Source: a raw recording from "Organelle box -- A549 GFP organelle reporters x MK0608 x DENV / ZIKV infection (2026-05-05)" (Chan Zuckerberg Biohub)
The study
Live A549 human lung adenocarcinoma cells carrying one GFP organelle marker and one mCherry virus reporter are filmed with or without dengue or Zika virus, and with MK-0608 (an inhibitor of viral genome replication) or its solvent DMSO.

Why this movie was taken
It is one field of well C3, an uninfected control given 30 µM MK-0608; the matching vehicle control is well C2. Top left: GFP-TOMM20 (mitochondrial outer membrane), a maximum projection that may not span the cells' whole depth. Top right: label-free phase, one plane. Bottom left: mCherry reporter pAL40, a dengue infection sensor; from general knowledge, such sensors sit in the endoplasmic reticulum and move into the nucleus when cut by viral protease. Bottom right: merge, GFP green, mCherry magenta. Four frames, at 0, 6, 12 and 18 h after the first; cells can move, divide or detach unseen between them. Spinning-disk confocal, 0.353 µm per pixel; fluorescence reduced in size, gamma 0.7, fixed contrast, brightest parts may saturate; no correction for bleaching, drift or focus. Fields of one well may overlap and are not independent replicates.

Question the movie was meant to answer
Without virus but with MK-0608, do the mitochondrial network, the sensor's distribution and the cells' number and shape change over 18 h, and how?

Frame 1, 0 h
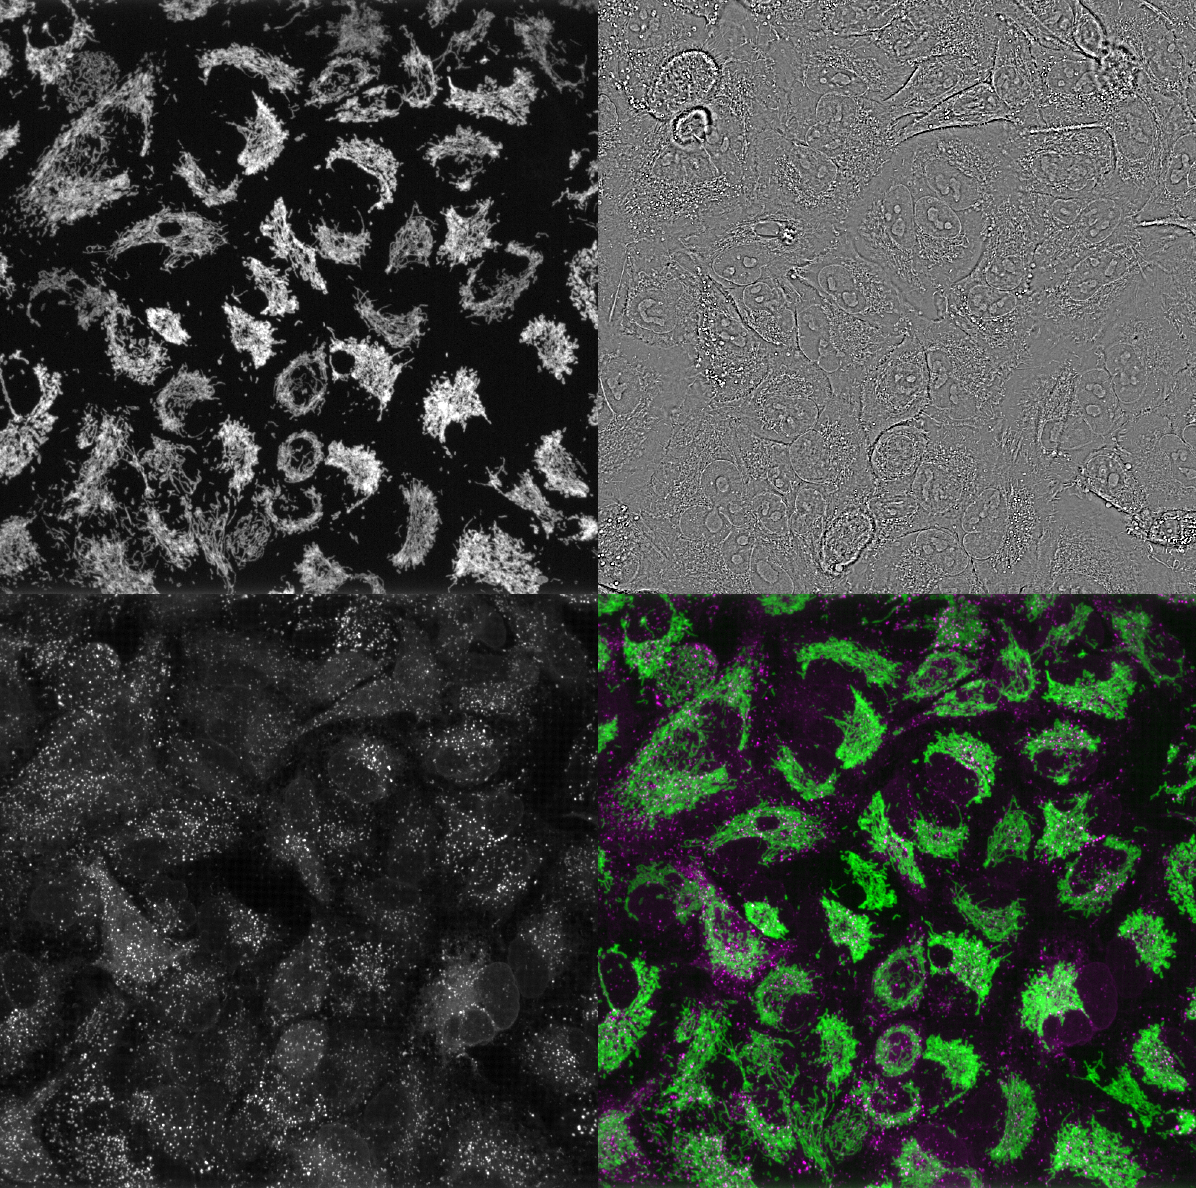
These A549 cells, a lung adenocarcinoma line, form a spread, nearly confluent sheet. Their mitochondria normally keep fusing, dividing and travelling along microtubules, and GFP-TOMM20 marks the outer membrane of that network. The sensor should stay out of the nucleus unless dengue protease cuts it, so with no virus present it tests for background release. MK-0608 is a 2'-C-methyl nucleoside that stops the viral RNA polymerase. Some related nucleosides are also used by the mitochondrial RNA polymerase, so the organelle is a sensible place to look for off-target harm.

At the first frame most cells look healthy. Mitochondria form dense webs of threads with some short pieces, gathered as caps, crescents or rings around nuclei. Phase shows cytoplasm filling much of the space between these webs, so the network is concentrated near the nucleus rather than reaching the cell edges. Nuclei carry clear nucleoli, and only a few cells are rounded and refractile, either dividing or dying. The sensor is a faint haze with many cytoplasmic puncta, probably lysosomes holding degradation-resistant mCherry, though aggregates are possible. Expression varies between cells, and a few nuclear regions hold faint signal, which without virus suggests some leak or overlying cytoplasm rather than cleavage.

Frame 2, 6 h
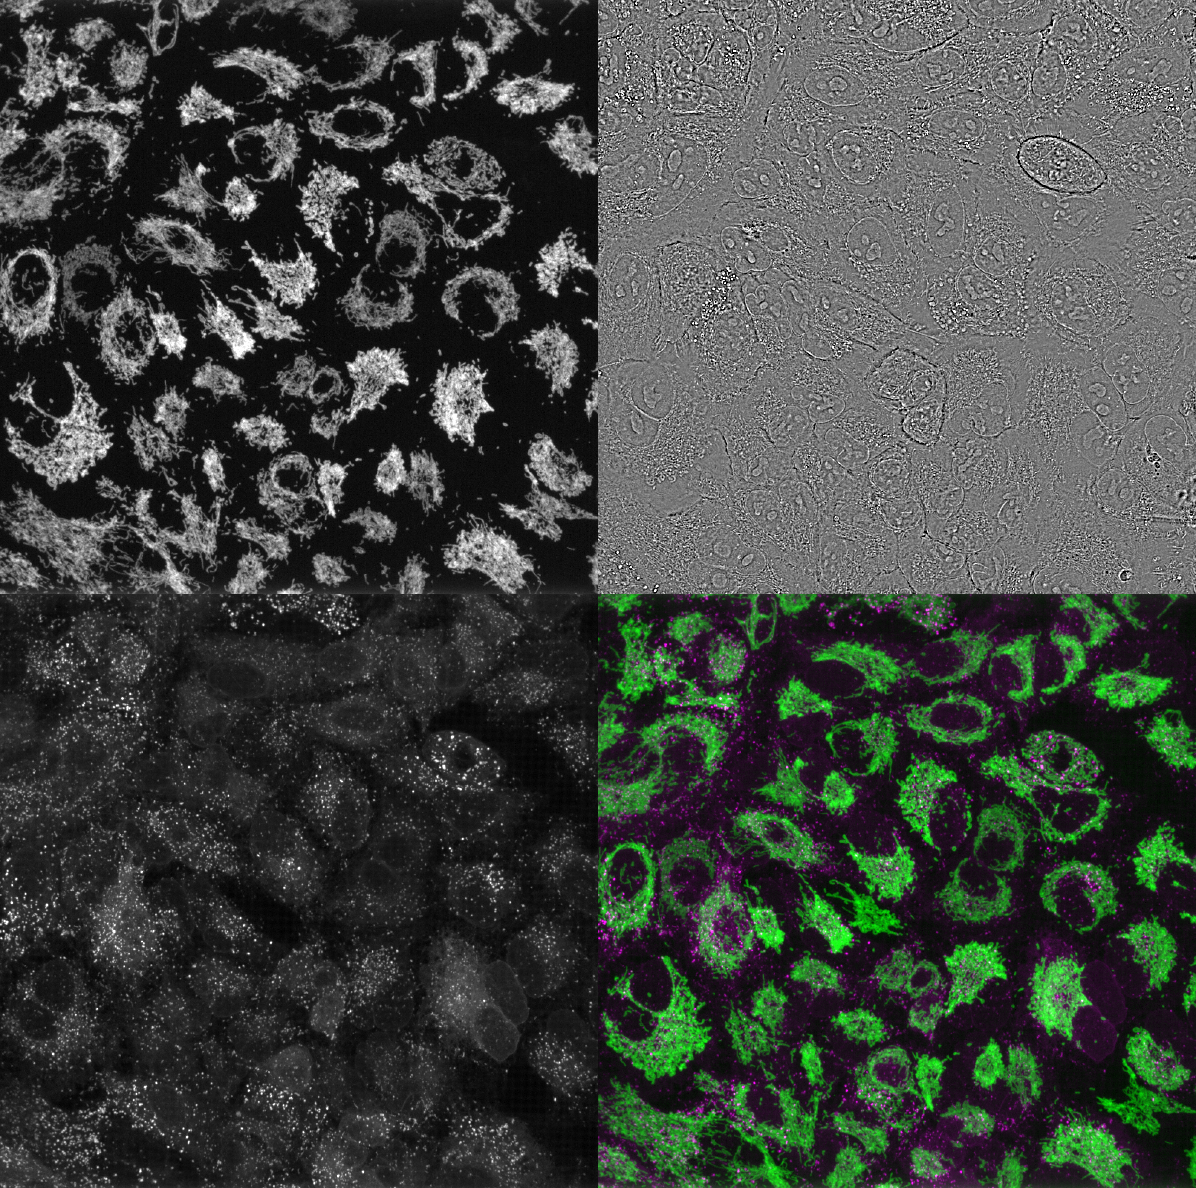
Over six hours the A549 cells rearrange, and at least one is caught in mitosis, so the drug has not stopped cells entering division. A sharply outlined oval cell has lost its nuclear outline and nucleoli. Its mitochondria are spread evenly through the cell around a small, irregular clearing that also excludes the sensor, and phase shows banded material there. This is most likely condensed chromosomes near metaphase, with endoplasmic reticulum and organelles kept out of the spindle region, rather than a dark interphase nucleus.

Elsewhere many networks have changed position or outline as cells crawl and mitochondria shift around nuclei, yet they remain perinuclear caps, crescents and rings of connected threads. Some large networks look more like a mesh of short segments, while others keep long threads. That mix suggests ordinary fusion-fission remodelling or a change in cell height more than collapse. Several small networks lie close together in the lower centre inside sharply outlined cells, possibly recent daughters.

The sheet stays nearly confluent, and the most refractile cells seen at 0 h are no longer evident; they may have respread, divided or left. The cell with the strongest local haze persists, and its haze lies over the mitochondria beside two dimmer nuclei, about three times brighter than they are. That is the pattern of uncut sensor in cytoplasm, not of release into nuclei.

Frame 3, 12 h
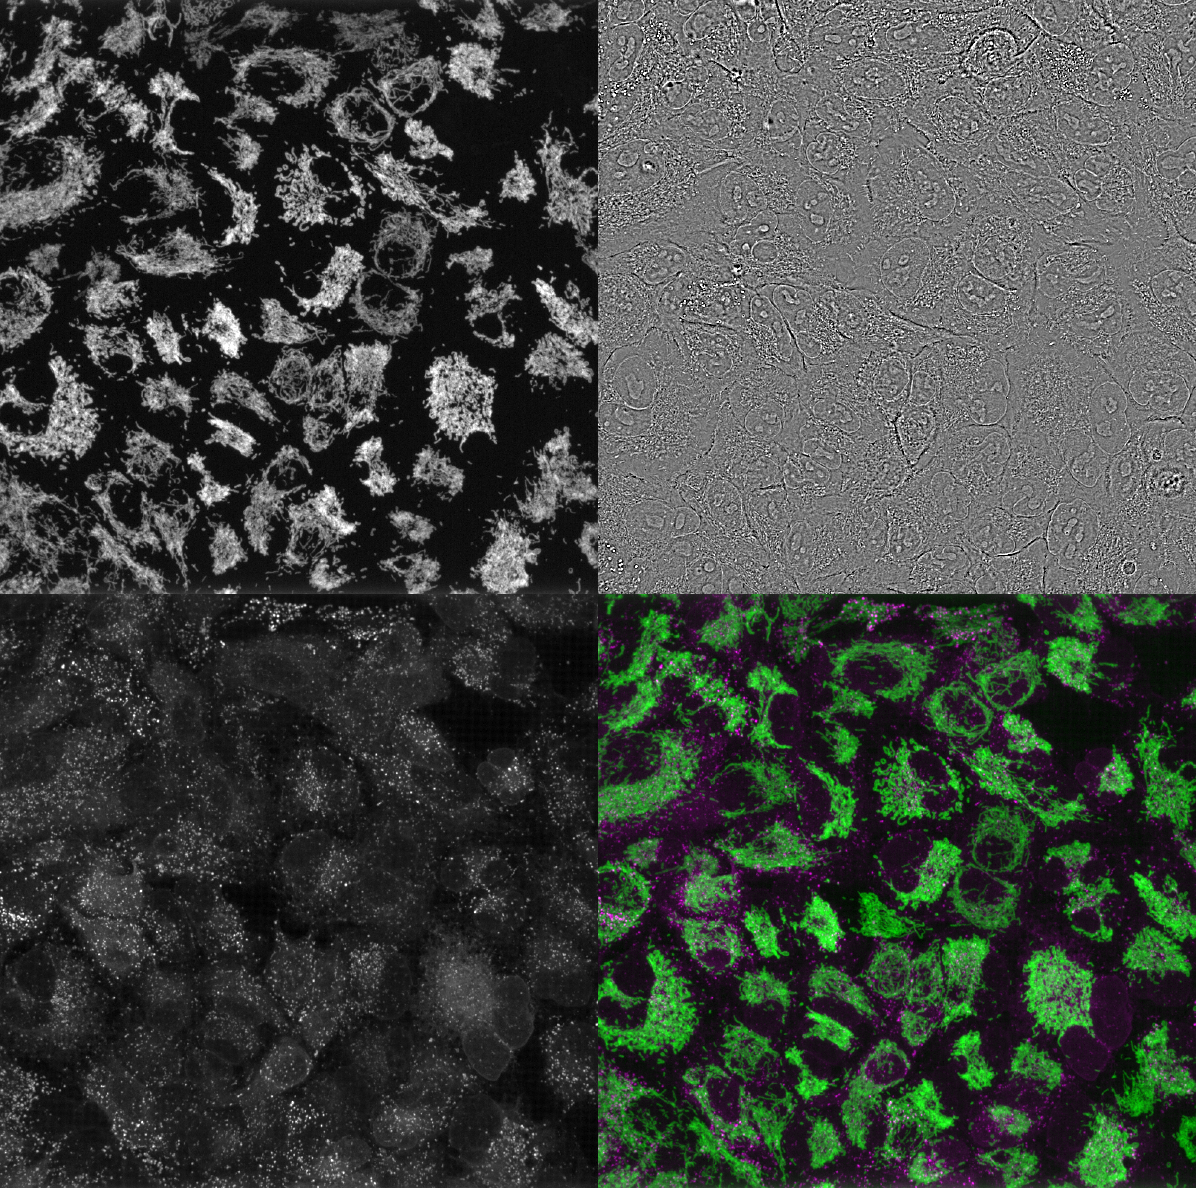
The sheet keeps remodelling and probably keeps dividing. One cell with unusually bright sensor, which at 6 h held a single mitochondrial ring, is replaced by two equally sensor-bright neighbours, each with its own network and with a clear boundary between them. No comparable bright cell lay nearby before, so they are probably its daughters, sharing sensor and mitochondria between them. The mitotic oval cell is gone, and two compact, puncta-rich cells flank its former place, though their descent is a guess. A rounded cell near the top has evenly dispersed mitochondria and banded material at its centre and may be in mitosis. A granular, vesicle-filled body at the right edge is harder to read and could be dying.

Most mitochondria remain threadlike, but shape now differs more between cells. One upper-central cell has thick, short, curled or loop-like mitochondria around its nucleus, and a close neighbour has some as well. Beaded short pieces were already present beside what is probably the same nucleus at 6 h, so this change seems gradual. The hazy-sensor cell's network has opened into a coarser mesh, from roughly 500 to 670 µm², as if it spread flatter. Fission, mild swelling or local stress could produce the curled forms. Similar thick, curled networks occur in vehicle fields, so they need not be a drug effect.

The compact lower-central group stays together with softer outlines, which fits cells flattening. The sensor remains haze and puncta. An oval, probably nuclear, signal within an arch of mitochondria is dimmer than at 6 h, although its rim is now easier to see, which argues against new cleavage.

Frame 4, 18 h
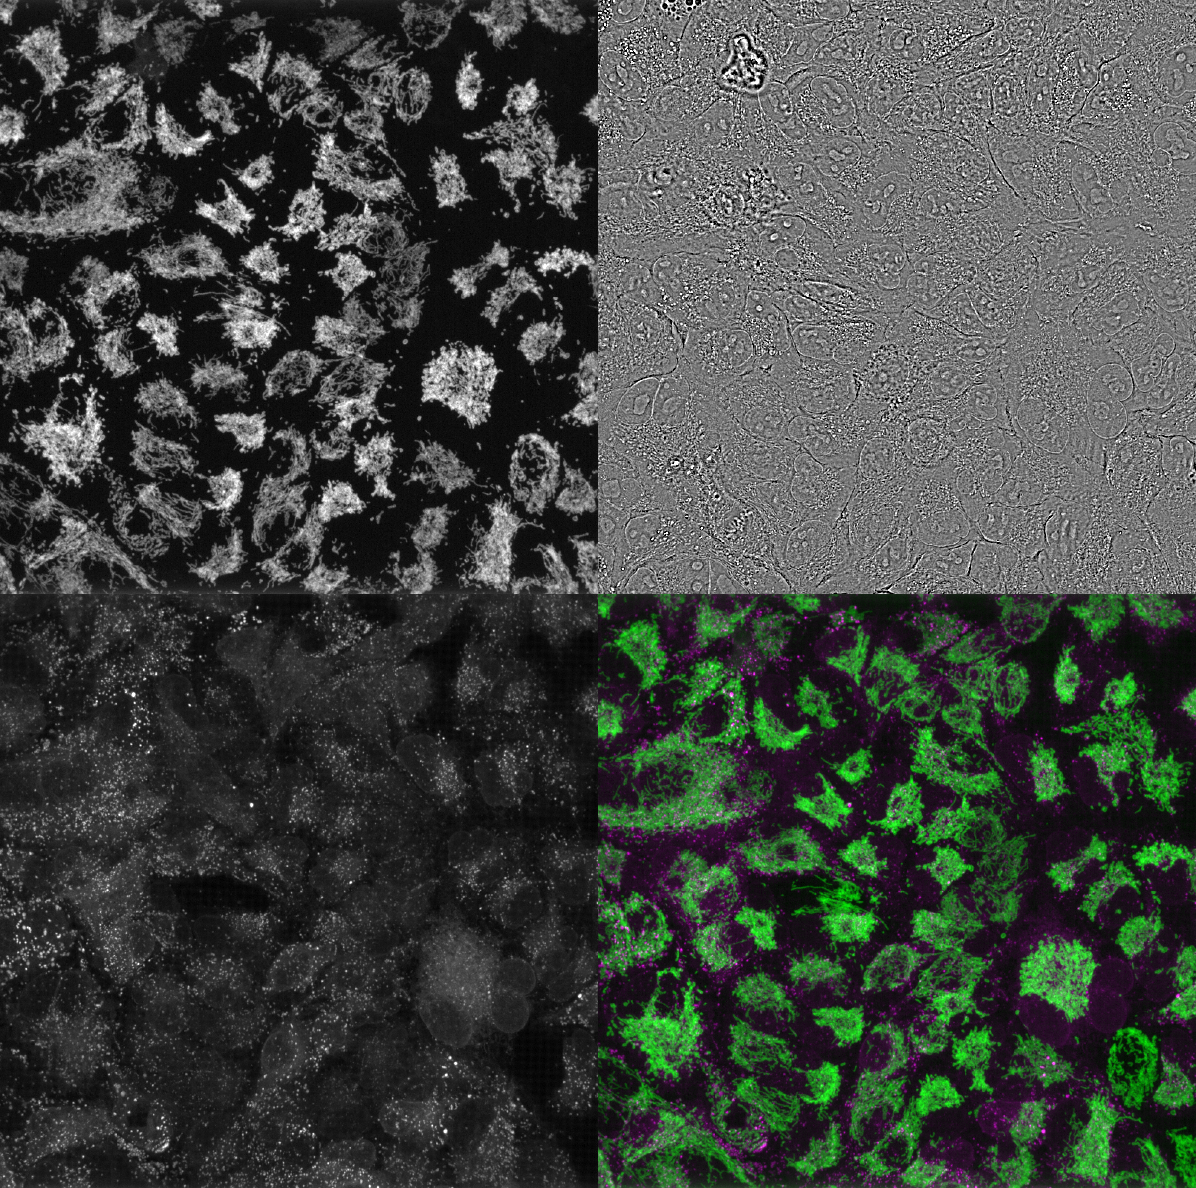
At 18 h the sheet is alive and still entering mitosis. In one flat cell toward the lower left, phase shows a short banded bar with no nuclear outline, and both mitochondria and sensor are excluded around it. This is most likely a metaphase plate, seen after at least 18 h in the drug. The two probable daughters of the bright-sensor cell remain side by side. Many central cells hold small, tightly packed networks, as expected from crowding and division.

No general mitochondrial collapse or obvious cell loss appears. The large open network at the left edge was already ring-like and cut by the frame border at 12 h; more of it is now in view, so the cell has moved inward and real spreading cannot be separated from that. A granular patch with dim TOMM20 now lies beside it, perhaps a stressed cell or remnant on top. The conspicuous curled mitochondria seen at 12 h are no longer evident, which fits reversible change, although that cell cannot be followed with certainty.

The hazy-sensor cell keeps its dense mesh of short pieces. One of its two nuclei now looks constricted into two lobes, while its nuclear signal stays as low as before. The oval sensor signal beneath the mitochondrial arch is about as bright as at 12 h, and no general nuclear accumulation appears, arguing against progressive release. One shrunken, refractile cell or remnant near the top, with only dim TOMM20, is probably dying. Damage stays isolated.

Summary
A549 cells maintain their mitochondria by fusion, fission and microtubule transport, and the network follows the shape, movement and division of each cell. Over 18 h without virus but with MK-0608, the sheet stayed alive, crowded and dividing. At 0 h most TOMM20 networks were threadlike caps, crescents and rings around nuclei. At 6 h an oval cell was in mitosis, with mitochondria dispersed around a sensor-free chromosome region. Between 6 and 12 h a bright-sensor cell probably divided into two equally bright neighbours. At 12 h one upper-central cell held thick, curled mitochondria, while most others kept threads. At 18 h another cell showed a likely metaphase plate, many small networks crowded the centre, and one shrunken cell near the top was probably dying. The sensor stayed as haze and puncta, and faint nuclear profiles present from 0 h did not brighten.

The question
The movie answers partly. Mitochondria were remodelled but stayed mostly threadlike, with no general fragmentation, swelling or loss. TOMM20 networks covered about 36% of the field at 0 h and 41% at 18 h, so cells were not obviously lost, though migration prevents a firm count. The sensor showed no progressive nuclear accumulation: one oval, probably nuclear, signal fell to roughly 60% of its first value. Cytoplasmic haze was steady, while puncta dimmed in every frame. Puncta dimmed alike in three vehicle fields of well C2, which fits bleaching or a shared culture change rather than the drug. Those vehicle fields also contain curled mitochondria, faint nuclear sensor and, where examined closely, mitotic cells, so none of these needs the drug. TOMM20 area grew by 15-17% in three MK-0608 fields and 21-43% in three vehicle fields, but the vehicle fields began sparser, so slower growth in drug is not shown; replicate wells at matched density are needed. TOMM20 shape also does not report respiration or mitochondrial transcription. Some 2'-C-methyl nucleotides do block human mitochondrial RNA polymerase in vitro (PMC3499576), and an 18 h view of the outer membrane could miss that.

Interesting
First, the hazy-sensor cell has its mitochondria gathered beside two large nuclei, faintly rimmed by sensor, and by 18 h one looks constricted into two lobes. It may be binucleate after failed cytokinesis, with the rim marking the nuclear envelope. Confidence is moderate; DNA and membrane stains in a z-stack would test it.

Second, a central area and one toward the lower right stay nearly sensor-free from 0 h although TOMM20 networks lie in or beside them; by 18 h one complete TOMM20 ring sits in the lower-right gap. These cells may have silenced or never carried the sensor, and so could hide infection in matched wells. Confidence is fairly high that sensor-poor cells exist; mCherry immunostaining or flow cytometry would test the cause.

Third, the curled mitochondria at 12 h seem to follow beaded short pieces beside the same nucleus at 6 h and are no longer evident at 18 h. They could reflect depolarisation, calcium stress or fission, but the cell was lost after 12 h, so confidence in recovery is low. Imaging every few minutes with a membrane-potential dye, in drug and vehicle, would test it.

